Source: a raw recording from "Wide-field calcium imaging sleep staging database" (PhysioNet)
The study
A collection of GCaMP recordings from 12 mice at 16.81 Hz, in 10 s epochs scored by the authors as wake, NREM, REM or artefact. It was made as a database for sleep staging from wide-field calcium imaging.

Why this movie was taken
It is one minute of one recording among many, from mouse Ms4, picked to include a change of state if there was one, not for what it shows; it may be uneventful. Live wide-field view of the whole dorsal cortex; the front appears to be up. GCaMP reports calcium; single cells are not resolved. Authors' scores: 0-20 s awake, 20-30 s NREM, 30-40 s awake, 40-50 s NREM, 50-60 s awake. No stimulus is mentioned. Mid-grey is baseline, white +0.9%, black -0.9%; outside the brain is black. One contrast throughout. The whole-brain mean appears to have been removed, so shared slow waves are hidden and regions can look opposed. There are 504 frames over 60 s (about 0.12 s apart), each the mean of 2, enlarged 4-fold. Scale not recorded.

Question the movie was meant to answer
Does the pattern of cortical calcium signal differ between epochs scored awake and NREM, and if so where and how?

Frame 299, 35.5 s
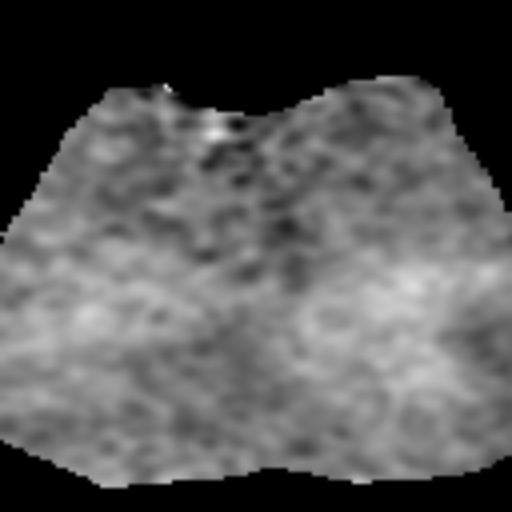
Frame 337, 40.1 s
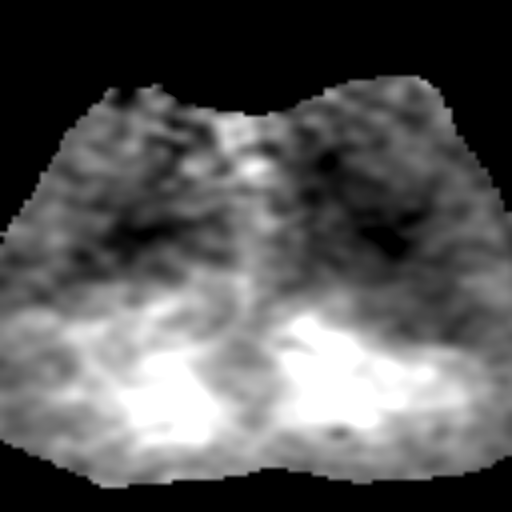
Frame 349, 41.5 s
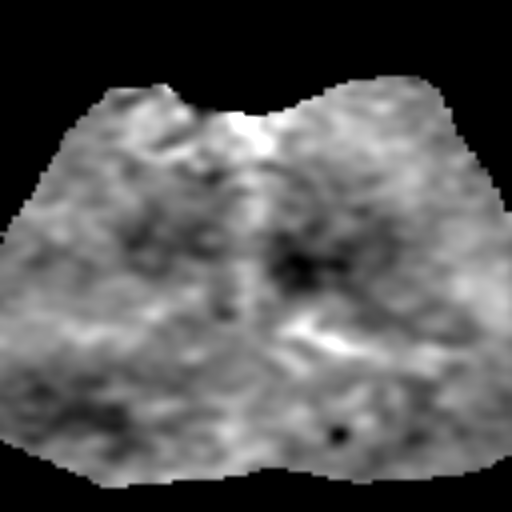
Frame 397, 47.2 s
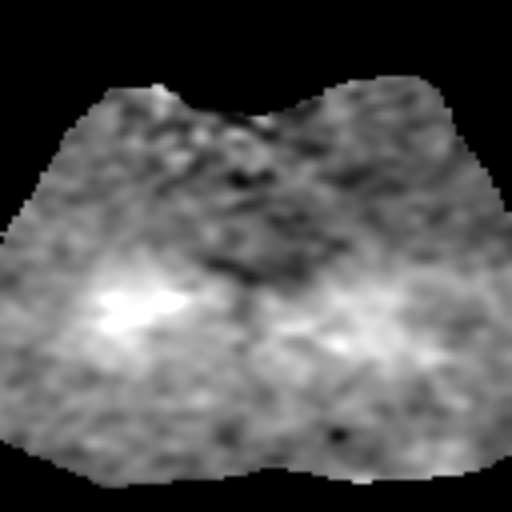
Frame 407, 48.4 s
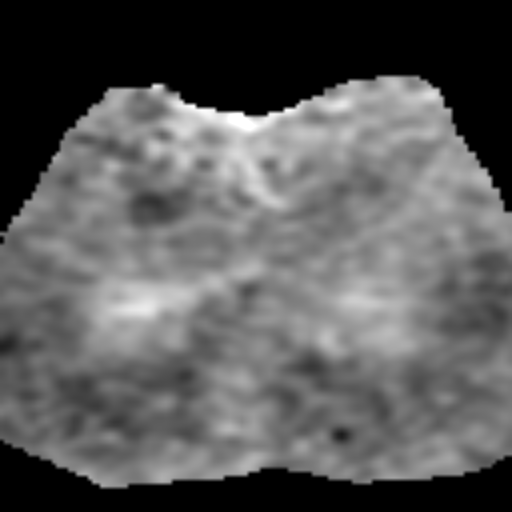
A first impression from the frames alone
Visual cortex runs a half-second pulse train that crosses the wake-to-NREM boundary and stops at presumed arousal. Seen: from about 38.3 to 41 s visual cortex repeatedly rises and falls on both sides about twice a second, while parietal cortex rises more smoothly; at 39.2 s visual cortex is low while parietal is high, and at 40.1 s both are very high. Smaller bilateral pulses occur at 22.3-25.6 s and 34.5-34.8 s, and almost none after 48.5 s. Established: delta-range alternation of firing and silence occurs in NREM and in drowsy wake. Inference: visual cortex may enter a local sleep-like rhythm before the rest of the dorsal cortex, and 10 s scoring may miss it. Two timescales in adjoining areas, with the fast one confined to visual cortex, is the strongest candidate for a state-related pattern here. Breathing movement remains an alternative.

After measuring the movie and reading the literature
Both visual cortices pulse together in one mouse
In three of four recordings from one mouse, and neither of two other mice, the left and right visual areas brighten and dim together about twice a second in bouts that cross wake and sleep scores; because the brain-wide average was removed, we cannot tell whether the rhythm belongs to visual cortex alone or is what is left of a wider wave.

What cannot be settled comes first. The movie has its brain-wide mean removed and held constant, so it cannot show whether visual cortex enters a rhythm before the rest of the cortex. There is no EEG, EMG, pupil or breathing record, so drowsiness is inference. Scored state does not predict pulse strength in this mouse (0.090 against 0.077, p 0.30).

What is seen is solid. Between 38 and 41 s both visual areas give five peaks about half a second apart, correlated at 0.92, while left parietal cortex is unrelated (0.02) and right parietal weakly related (0.35). The left trace has a spectral bump at 1.8 Hz that matched noise never reached in 1000 trials, and the sides are in phase. The rhythm is loose, with about half of the intervals near half a second.

The first reader saw the peak of something longer. The left visual area pulses from about 4 s, in wake-scored time, with bouts near 9, 25 and 39 s, and stops by about 48 s, inside the last NREM-scored epoch. It recurs in two other recordings of this mouse, is weak in a fourth, and is absent as a train in Ms11 and Ms2. Adding the rhythm to those movies at half strength would have been visible in nearly all epochs. This is 3 of 4 recordings and 1 of 3 mice.

Movement is an unlikely source. Anterior texture flicker is flat while the visual signal changes five-fold, and that measure responds to an added texture of 0.02%. Yet texture components share 23% of the visual variance in this movie, and a smooth breathing signal would escape the test.

Could the processing have made it? Not the rhythm, but possibly its place. A simulated wave strongest at the front, with its mean removed, gives opposite front and back and a nearly quiet parietal band, much like the data. Non-visual components account for about 80% of the visual band, as leakage from mean removal or a shared wave would. Sharp patch edges and the left-right inequality favour a visual source, but only at about even odds.

The nearest paper, PMC9653484, has a symmetric visual-retrosplenial component with sub-second, delta-range events not tied to EEG delta. PMC5648115, from the same laboratory, shows delta-band homotopic visual maps in wake and front-back opposition under anaesthesia after the same subtraction. What is left as new is the bout timing and abrupt stop, in one mouse. The observation is confirmed; the local-sleep reading is undecided.

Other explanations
1. A wider delta wave reshaped by mean subtraction: about 30%. A simulated frontal-high gradient, after mean removal, gives VR 0.85, parietal 0.22, frontal -0.74 relative to VL, similar in form to the data (parietal -0.05, frontal -0.49). Silent visual patches in uniform cortex give 1.00, -0.20, -0.20, a poorer fit. Against: sharp edges, left larger than right. Pulses have little skew (0.09 to 0.32 left), so sign is not proved.
2. Breathing or displacement: about 7%. For: texture components outside visual cortex explain 23% of the visual band in fc5 (null 6%), 12% and 8% in fc4 and fc2 (null 7%). Against: anterior texture flicker is 0.042-0.043 in every epoch while the visual signal changes five-fold; an added 1.9 Hz texture of only 0.02% would have raised it to 0.045. Smooth brightness change from breathing would escape this test.
3. Aliased heartbeat: about 3%; 10 Hz would fold to about 1.6 Hz by arithmetic, but should be steady and vascular.
4. Eye movement, blink or LED leak driving visual cortex: about 10%; no eye record, untested.
5. Abnormal discharge in one animal: about 5%; untested.
These overlap with the source split above and do not sum to 100%.

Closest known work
Nearest: PMC9653484 (opened at passages). Cortex-wide calcium imaging in wake, NREM and REM; first component is visual plus retrosplenial, symmetric, events about 0.92 s, strong 0.5-4 Hz power not correlated with EEG delta. Same: bilateral visual delta-range events not tied to EEG delta. Differs: power highest in REM; passages read do not describe bouts across wake/NREM scores. Left as new: only the bout timing and abrupt stop, in one mouse.
PMC5648115 (opened): same laboratory; global-signal regression; 0.4-4 Hz awake maps with focal homotopic visual coupling; under ketamine/xylazine, anterior-posterior anti-correlation and a peak near 1.5 Hz absent in wake. This is the direct precedent for rival 1. Differs: anaesthesia, not sleep.
PMC7758730 (opened at passages): 3-6 Hz visual widefield power rises in disengagement, mostly global. Differs: faster band, task.
PMC12894671 (opened at passages): spontaneous 5 Hz bouts in V1, with similar retrosplenial bouts; voltage imaging.
PMC4686423 and PMC6342525, opened at passages: local slow waves by thalamic reticular activation; sensory-specific NREM rhythms, mostly somatosensory.
PMC6476345 (opened at passages): synchronized states, general only.

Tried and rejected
Duplicate frames (none) and saturation (0.2% of brain pixels). AR(1) noise (rejected in 3 Ms4 movies, not in fc1 or Ms2; Ms11 gives p 0.001 at 3.7 Hz, a different frequency). Interhemispheric travel (lag 0). State difference (p 0.30). Parietal slow events as gate (r 0.02, 0.13, -0.14). Texture motion proxy (partial overlap, does not follow bouts). Partial correlation and simulated gradients: do not separate a visual source from a subtracted wider wave. Box grid: largest train-to-late ratio is posterior (4.1-5.5, median 1.9), with one right frontal box at 3.5.

